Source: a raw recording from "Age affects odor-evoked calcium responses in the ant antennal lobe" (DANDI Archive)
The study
The authors image odour-evoked calcium signals in the antennal lobe of living clonal raider ants (Ooceraea biroi), giving general odorants, alarm pheromones or paraffin oil solvent to ants about two weeks or two months old.

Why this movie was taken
It is one of many recordings collected to compare odour coding between ages; it was not chosen for what it shows and may be uneventful. This is an 18-day-old worker, right antennal lobe, given 48% propionic acid, a general odorant. GCaMP6s (brighter when calcium rises) is in Orco-positive olfactory sensory axons in the glomeruli. Up is lateral, right anterior, though the picture may be rotated or mirrored. Top row: mean of 4 planes 25-70 µm deep; bottom: 4 planes 85-130 µm deep; other glomeruli are missed. Left: fluorescence, contrast set separately for each row. Right: dF/F against the first 3 volumes (dark grey none, brighter a rise, black -25% or lower). 40 volumes, 1.21 s apart, 0-47.18 s; 0.385 µm per pixel. Odour triggered 2.4-7.4 s. Planes were aligned in x and y only: depth shifts can cause flicker or bright and dark mottling, and bleaching can cause slow dimming.

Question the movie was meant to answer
Does calcium in the glomeruli change after propionic acid is given, and if so where, when and for how long?

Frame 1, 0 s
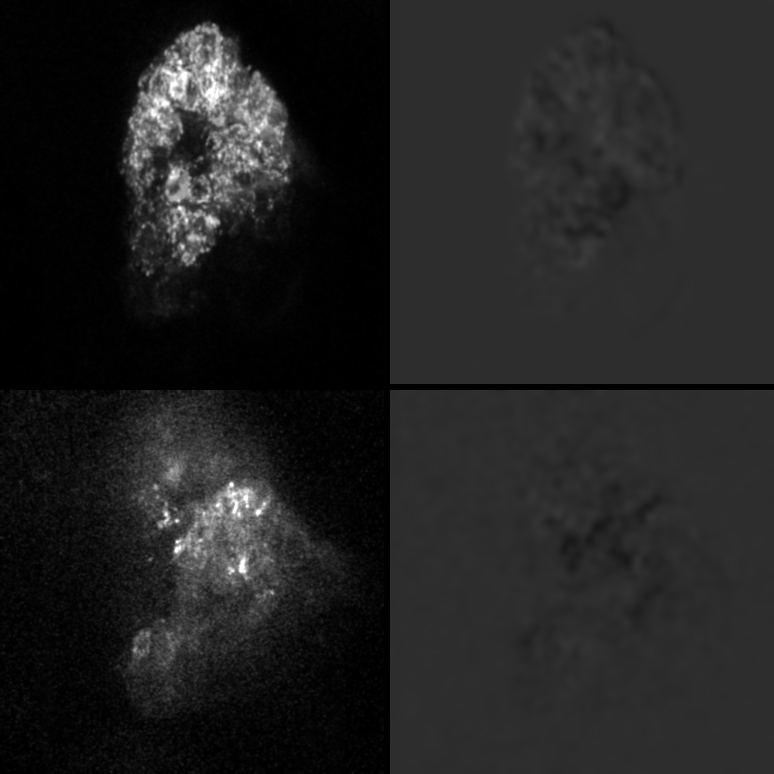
The antennal lobe, the ant's first olfactory relay, is at rest before the odour arrives. Odorant receptor neurons in the antenna use a receptor paired with the co-receptor Orco, and send axons into glomeruli, where they synapse onto projection neurons and local interneurons. In other insects, and probably here, axons sharing a receptor converge on one glomerulus, so an odour's identity becomes a pattern of active glomeruli. Clonal raider ants have roughly 500. When receptors open, spikes reach the terminals, calcium enters through voltage-gated channels, and GCaMP6s brightens, reporting sensory input rather than the lobe's output.

In the shallow planes, GCaMP-filled terminals pack into rounded glomeruli, some with brighter rims, around a core nearly free of labelled axons, probably occupied by other neurites. Deeper, a sparser cluster with bright puncta, perhaps axon bundles, and a separate faint glomerular group remain visible; scattering may contribute to their dimness.

This resting brightness mixes indicator level with basal calcium, so it does not rank glomeruli by activity. dF/F is near zero with only faint mottling, as expected for a volume that helps define the baseline. Propionic acid will test which of these axons respond, and for how long.

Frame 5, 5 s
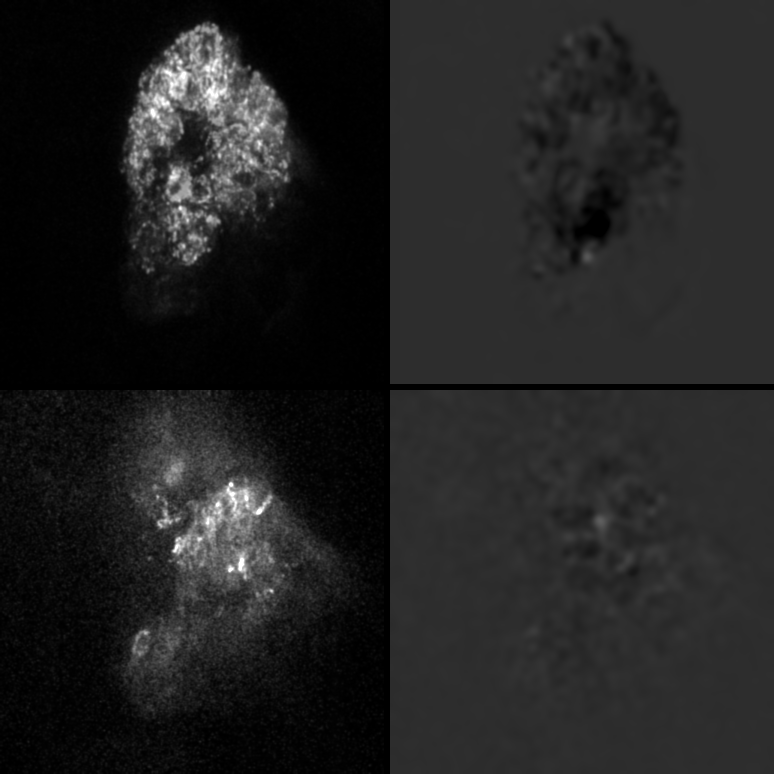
About one to two seconds after the odour trigger, Orco-axon GCaMP signal starts to fall across the shallow lobe. It was flat before the odour, and is about 3% down at 4 s and 7% down at 5 s. Isopropanol given to this same ant in another recording changes the signal after the same delay, in the opposite direction, so the timing fits odour arrival. If calcium is really falling, propionic acid may be silencing axons that fire at rest, either by inhibiting their receptors or through GABAergic local interneurons acting on their terminals; presynaptic GABA inhibition of these axons is established in *Drosophila* (PMC6957311).

The deepest drop is one patch of glomeruli at the nominally medial end, which appears near 4 s and reaches about -40% at 5 s. Tissue movement may contribute there, because a small bright spot borders the patch and the lobe already made a comparable swing in pattern between 1 and 2 s, before any odour. No glomerulus yet shows a convincing calcium rise, despite continuing odour.

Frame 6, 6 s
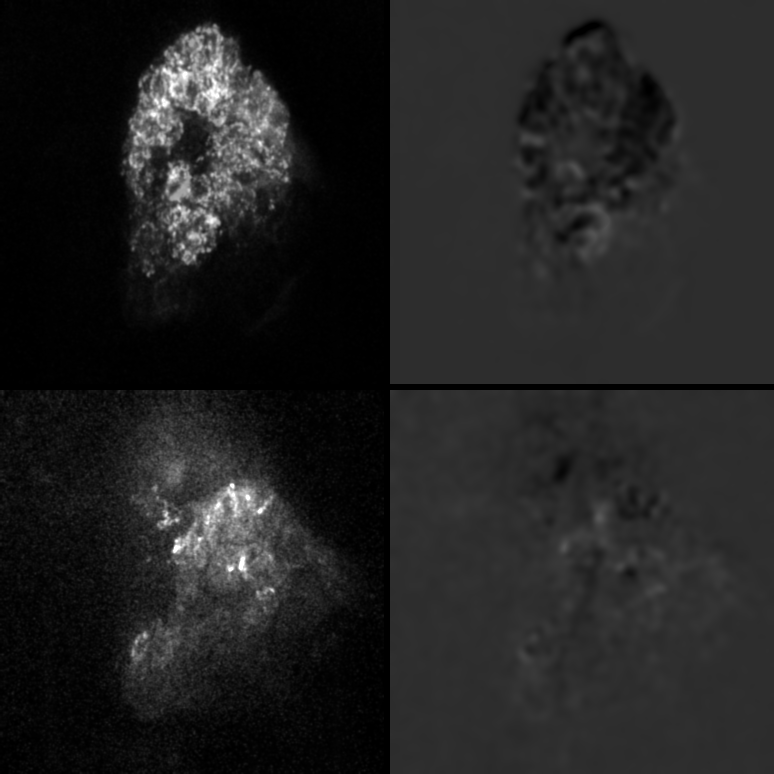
The lobe rocks in depth at this moment, on top of a fall in GCaMP signal that is still growing. The medial glomeruli that had dimmed return to baseline within one volume, while odour is still due to be on until about 7.4 s, so that local drop is probably largely movement rather than sustained silencing. The terminals' fine pattern now resembles the one at 1 s, before the odour, and the lobe's mean signal barely changes in this step. Rocking of this size therefore predates the odour and redistributes signal without removing much of it.

Bright bands beside dark ones at the lateral tip and the anterior and posterior margins, and a faint deep glomerulus that dims, fit glomeruli sliding through the imaged planes, perhaps from muscle contraction or haemolymph pumping. The anterior glomeruli differ: their loss deepens steadily, to about -12%, which could be the start of odour-linked suppression. No whole glomerulus brightens convincingly, so excitation by propionic acid remains undemonstrated, and motion could hide a weak response.

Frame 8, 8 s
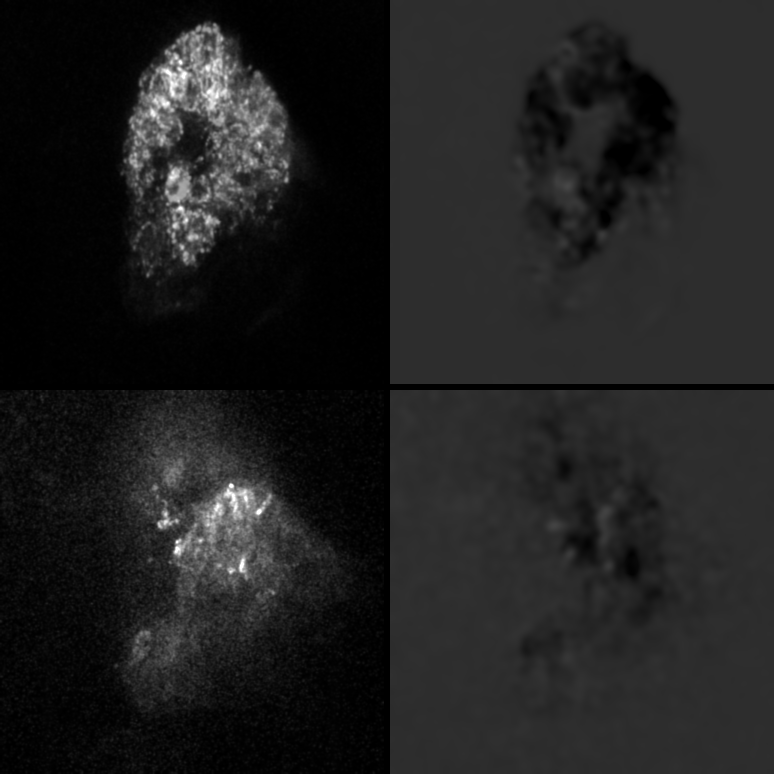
Orco axons now lose GCaMP signal broadly, about a second after the odour is due to end: about -13% on average in the shallow lobe, -20% in the anterior glomeruli, and about -12% in the deep planes. This is too abrupt for bleaching. Movement does not explain it well either, because the dimming anterior terminals keep the fine pattern they had before the odour, and both depths fall together, whereas the earlier rocking left the mean unchanged. Receptor inhibition or GABAergic interneurons could lower terminal calcium this widely; acid reaching the tissue might also dim the indicator, which is a guess. The blurring of one deep rim still suggests some depth shift.

One glomerulus beside the axon-poor core is spared, less than 10% above baseline, so it is at most weakly excited. Insect acid sensing relies largely on ionotropic receptors, yet Orco neurons need not be blind to it: one *Drosophila* Orco neuron responds to propionic acid (PMC9020824), and in another ant the acid-linked co-receptor Ir8a is found in some Orco neurons (PMC11160473).

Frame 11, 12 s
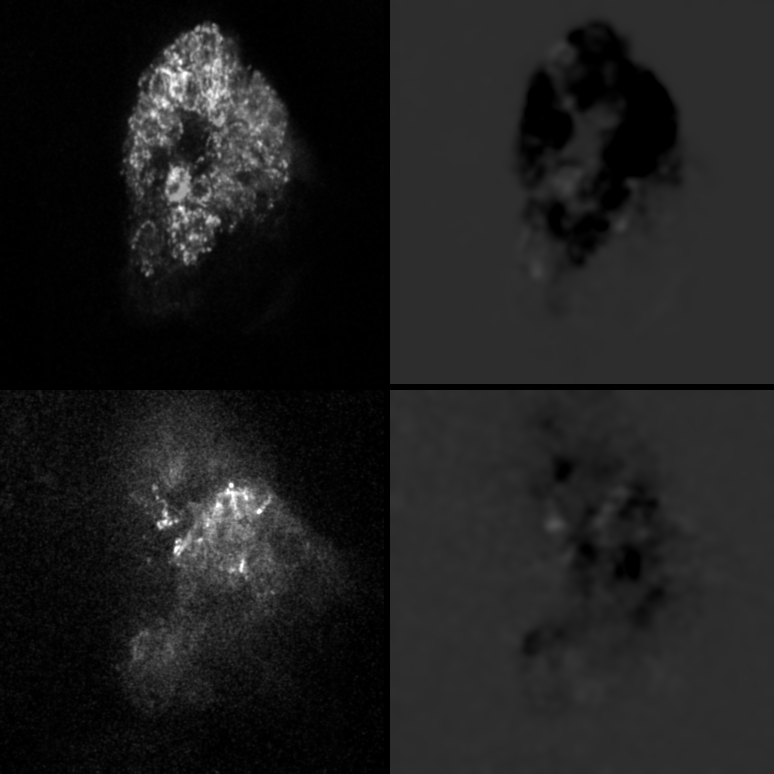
Orco axons keep dimming after the odour should have ended, with no recovery by nearly 5 s after offset. The shallow lobe averages about -23% and the deep planes about -17%. Scattered anterior patches merge by 10 to 11 s into one large region, now at about -33%, and the posterior-lateral glomeruli and medial end lose roughly a quarter. The fall is steady, 2 to 5% per volume, and the anterior terminals still show nearly the pre-odour fine pattern, so the same axons are probably in view and dimmer. Lingering odour, prolonged GABAergic inhibition or acidification could outlast the stimulus; isopropanol responses in this ant also outlast it.

A small depth shift adds to this. A rimmed glomerulus at the posterior-medial corner sharpens in the shallow planes while a rim at nearly the same place fades in the deep planes, though these could be two glomeruli.

The glomerulus beside the axon-poor core stays within 10% of baseline, and its rimmed neighbour dims by about a quarter. No propionic acid excitation is convincing.

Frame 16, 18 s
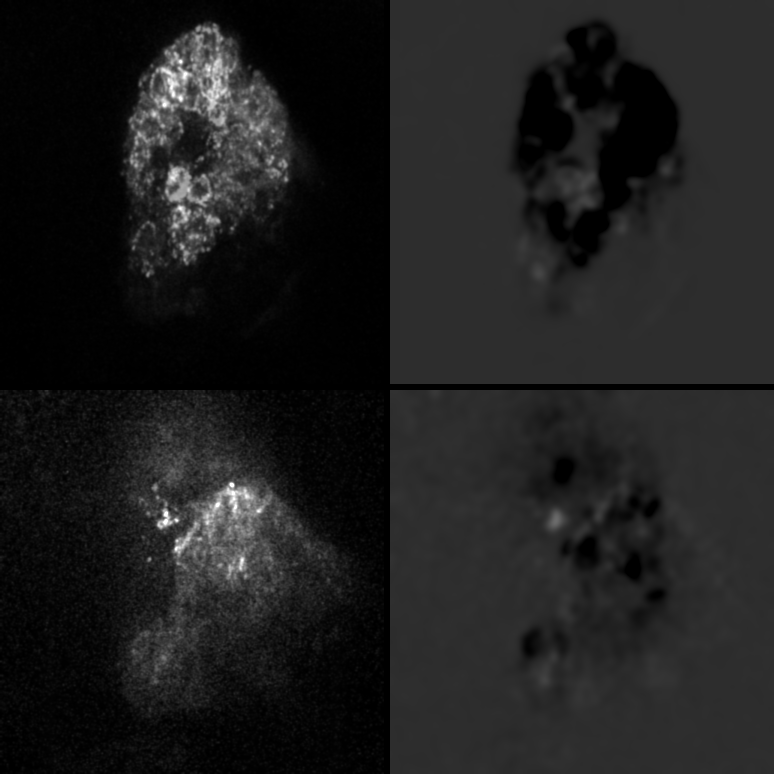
The suppression of GCaMP signal in the Orco axons has levelled off. The shallow mean reached its lowest value, about -27%, near 14 to 15 s, and has stayed close to it, while the deep planes sit near -20%. Bleaching would not fall this fast and then stop. A second propionic acid trial in this ant shows a similar slow fall, with the posterior-lateral and medial glomeruli again among the strongest losses, which favours an effect tied to the odour over chance displacement. Whether calcium, indicator chemistry or both changed is not shown.

Local changes in pattern ride on this plateau. The small rimmed glomerulus beside the spared bright one, visible since the start, had dimmed by about a quarter at 12 s and is back near baseline by 17 to 18 s. Posterior deep axon puncta have brightened gradually since about 12 s, to some 20 to 30% above baseline, while other deep puncta fade. A calcium rise in these axons is possible, but such neighbouring gains and losses better fit small depth shifts. No clear odour-driven excitation has emerged.

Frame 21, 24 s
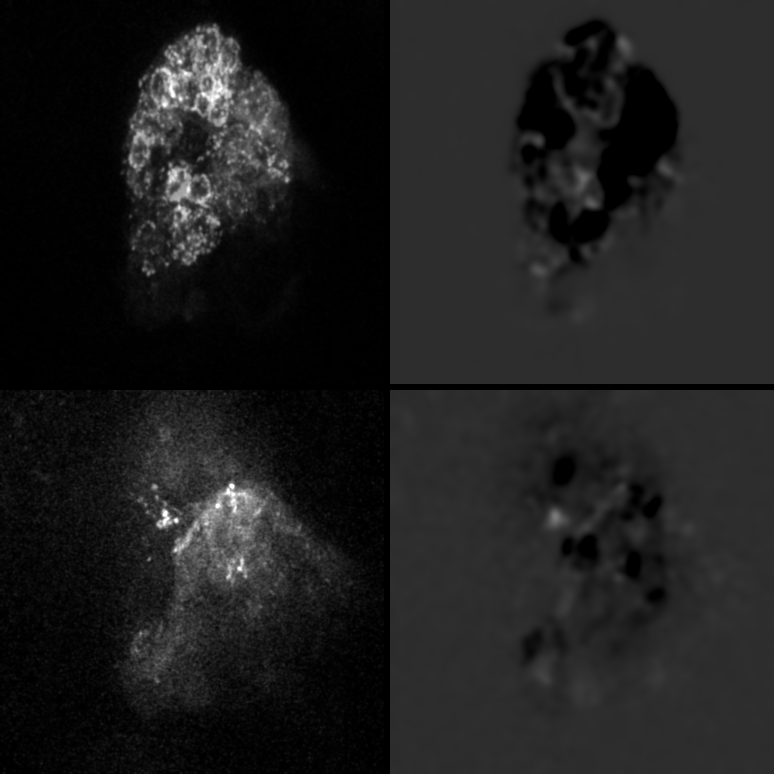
Depth rocking dominates the fast changes, while the slow suppression of the Orco axons holds beneath it. Outlines of several lateral and posterior glomeruli emerge at 19 s, fade by 22 to 23 s and return at 24 s, when their terminal-rich rims look crisp. A calcium rise could also outline a rim, because the GCaMP-filled axon terminals lie there. However, the mean signal hardly changes as the pattern flips, separate glomeruli switch together, and similar swings occurred before the odour. Deep puncta at the medial end brighten by about 30% at 22 s as the shallow rims fade, which supports movement. Body or muscle movement is a possible driver, but nothing here identifies it.

About 17 s after offset the anterior loss is still about -37%, and the posterior-lateral loss has deepened to about -45%. The lateral tip has begun to ease. Prolonged suppression probably explains much of this, with some displacement added, because fine terminal patterns now differ more from baseline. The glomerulus beside the axon-poor core is no brighter overall, so an odour-evoked rise remains undemonstrated.

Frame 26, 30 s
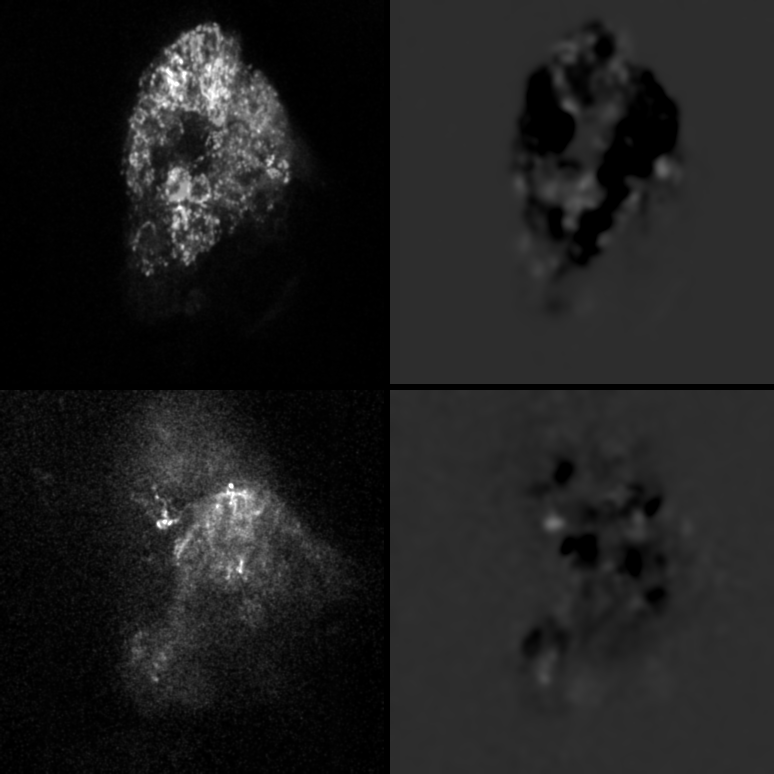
The most lateral shallow glomeruli are recovering, while the lobe keeps rocking in depth. Their GCaMP loss eases from about -18% at 24 s to -9% at 30 s, and the shallow mean from about -25% to -19%. The posterior-lateral glomeruli move the other way, to about -51%. Uneven recovery argues against bleaching as the main cause and would fit glomeruli leaving suppression at different rates, though displacement may contribute.

The faster changes look like movement. At 24 to 25 s the lateral glomeruli show crisp, axon-rich rims; by 27 s those rims give way to denser clumps of terminals, and the pattern partly reverses at 29 s. A deep posterior-medial glomerulus changes in step, from a faint rim to bright puncta at 27 s and weaker ones at 30 s. Independent glomerular calcium signals would be unlikely to switch together like this. Haemolymph pumping or muscle contraction could drive it, and one volume every 1.21 s may undersample a faster rhythm.

The glomerulus beside the axon-poor core stays within several per cent of baseline, so no excitation of Orco axons is demonstrated.

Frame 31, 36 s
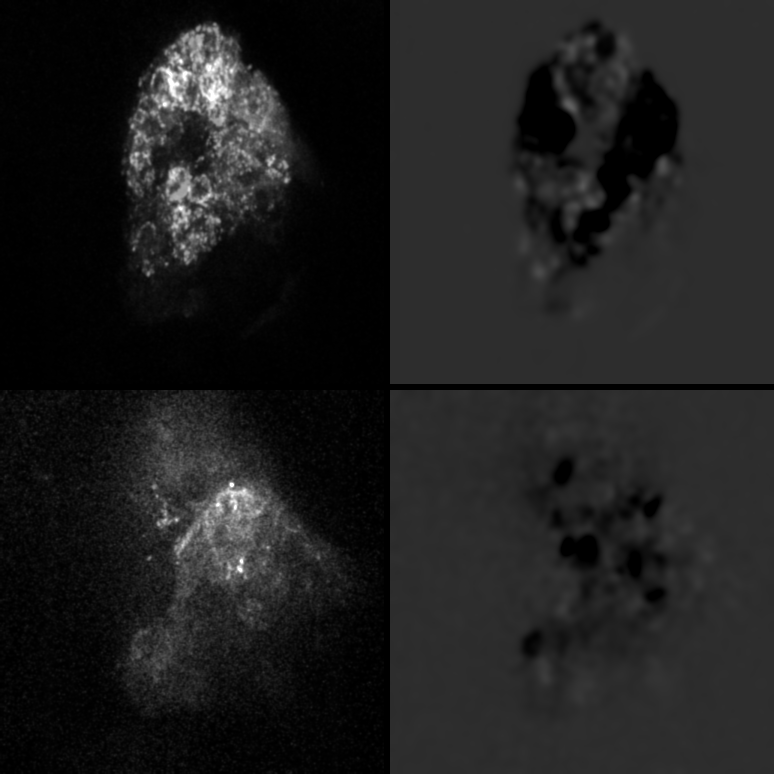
Recovery in the lateral part of the lobe is nearly complete about 29 s after offset, but not elsewhere. The lateral tip is back within about 5% of baseline, the anterior glomeruli remain near -35%, and the posterior-lateral glomeruli have settled at about -55%. If the dimming is suppression of Orco axons, it is lasting very different times in different glomeruli; bleaching may contribute to what remains.

Small depth shifts continue. Shallow lateral and medial rims look somewhat crisper at 36 s, and the deep posterior-medial glomerulus again trades its puncta for a faint rim, with puncta partly returning at 35 s. A small glomerulus medial to the deep cluster has gained a clear terminal-rich rim since about 33 s.

The deep posterior axon puncta change most: their gain of about 20% at 30 s is mostly gone by 31 s, and they are about 25% below baseline by 36 s. A calcium transient ending in those axons is possible, but axons leaving the plane is more likely. The glomerulus beside the axon-poor core is back at baseline, so Orco axons show no demonstrated excitation by propionic acid.

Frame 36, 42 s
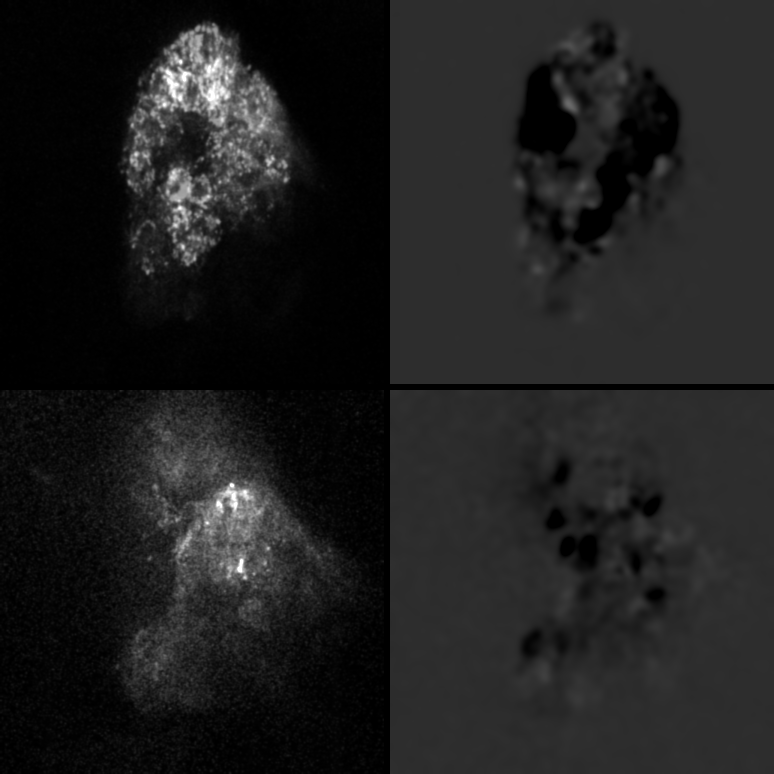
About 35 s after odour offset, the anterior Orco axons are partly recovering. Their GCaMP loss eases from about -36% near 34 s to -28%, first in the anterior-lateral part, which breaks up by 41 to 42 s, while the more medial part stays depressed. The posterior-lateral glomeruli hold at about -53%. Such partial recovery suggests that bleaching is not the main cause in the anterior glomeruli, and fits slow release from suppression as well as it fits tissue returning into the planes.

In the deep planes, the same posterior axon puncta that brightened between about 12 and 30 s keep fading, to some 45% below baseline, leaving a well-defined new loss beside the cluster. Puncta at the cluster's lateral end are slightly brighter from about 39 s. A late calcium change in a few Orco axons cannot be excluded, but neighbouring gain and loss better fit axons sliding through the planes.

The glomerulus beside the axon-poor core stays at baseline. No excitation of Orco axons by propionic acid is demonstrated.

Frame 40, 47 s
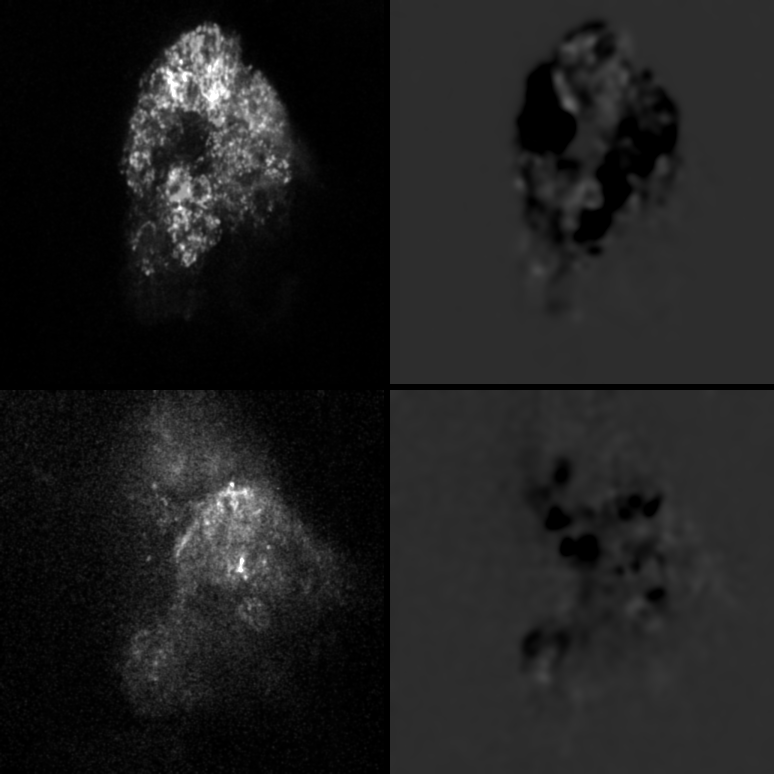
The recording ends about 40 s after odour offset with the Orco axons only partly recovered. The shallow lobe averages about -17%: the lateral tip is at baseline, the anterior glomeruli are near -26%, and the posterior-lateral ones remain about half as bright as at the start. The deep planes stay near -16%. Persisting suppression, bleaching and displacement could each contribute to this remainder.

In the deep cluster, the lateral axon-like puncta that had brightened slightly fade again by 46 to 47 s, and the posterior puncta end about 57% below baseline. The small glomerulus medial to the cluster keeps its rim. Small depth shifts remain the simplest reading of these local changes.

The glomerulus beside the axon-poor core shows no rise. Propionic acid is therefore followed by a broad, slow loss of GCaMP signal, with no convincing excitation in any glomerulus. Suppression of resting Orco-axon calcium is a plausible cause, though an effect of acid on the indicator is possible. Motion could mask a weak or brief rise, and unsampled glomeruli or Orco-negative neurons could carry other responses.

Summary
Orco-positive sensory axons carry antennal odour input into glomeruli, and GCaMP6s there reports calcium in their terminals. Before the odour, the shallow lobe shows packed glomeruli around an axon-poor core, and the deep planes show a sparser cluster with bright puncta. The lobe already rocks slightly in depth, without changing its mean signal. From about 4 s, one to two seconds after the trigger, signal starts to fall; a medial patch drops sharply at 5 s and rebounds at 6 s, probably through movement. The broad fall continues steadily after the odour should have ended, to about -27% in the shallow lobe near 14 to 15 s and about -20% in the deep planes by 16 to 20 s. Anterior terminals keep their fine pattern while dimming through 12 s. Afterwards rims and puncta switch together as the lobe rocks. The lateral glomeruli recover by about 36 s, the anterior ones partly by 47 s, and the posterior-lateral ones stay about half as bright.

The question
Yes for GCaMP signal, probably but not certainly for calcium: the change after propionic acid is mainly a decrease. It begins near 4 s, reaches its trough at about 14 to 19 s and is incompletely reversed at 47 s (shallow mean -17%). It is strongest in the anterior, posterior-lateral and medial shallow glomeruli. Preserved anatomy to 12 s, dimming at both depths together, and a similar fall in a second propionic acid trial in this ant favour a real loss of signal over displacement. Receptor inhibition, GABAergic inhibition of terminals, or acid dimming of the indicator could cause it. Depth movement explains many local flickers, and bleaching may add to the late remainder. No glomerulus shows convincing excitation; a weak, masked or unsampled rise remains possible.

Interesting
1. The slow dimming recurs with propionic acid: about -29% in a second trial in this ant, and about -26% and -13% in two others. In both trials of this ant the posterior-lateral glomeruli lose about half their signal, whereas isopropanol raised the same region by about 30%. Ethylpyrazine in another ant gave only a slow drift. Confidence is moderate that the loss is linked to the odour, low for its mechanism. Paraffin oil trials, a dose series, GABA blockers, and a calcium-insensitive or pH marker in the same axons would test this.

2. One glomerulus beside the core stays within 10% of baseline while its surroundings dim, and its rimmed neighbour falls by about a quarter at 12 s and recovers by 17 to 18 s. Their axons may differ in sensitivity to suppression, or have moved through the planes. The slight gain in the spared one did not recur in the second trial, so confidence in excitation is low. Three-dimensional alignment and repeated trials would separate these.

3. Many glomeruli have terminal-rich rims, and a smooth, curved line borders the deep cluster posteriorly from 18 s. Sensory axons may occupy glomerular shells, and the line may be an axon bundle. Confidence is moderate for rims, low for the bundle. High-resolution stacks with synaptic and projection-neuron labels would show this.

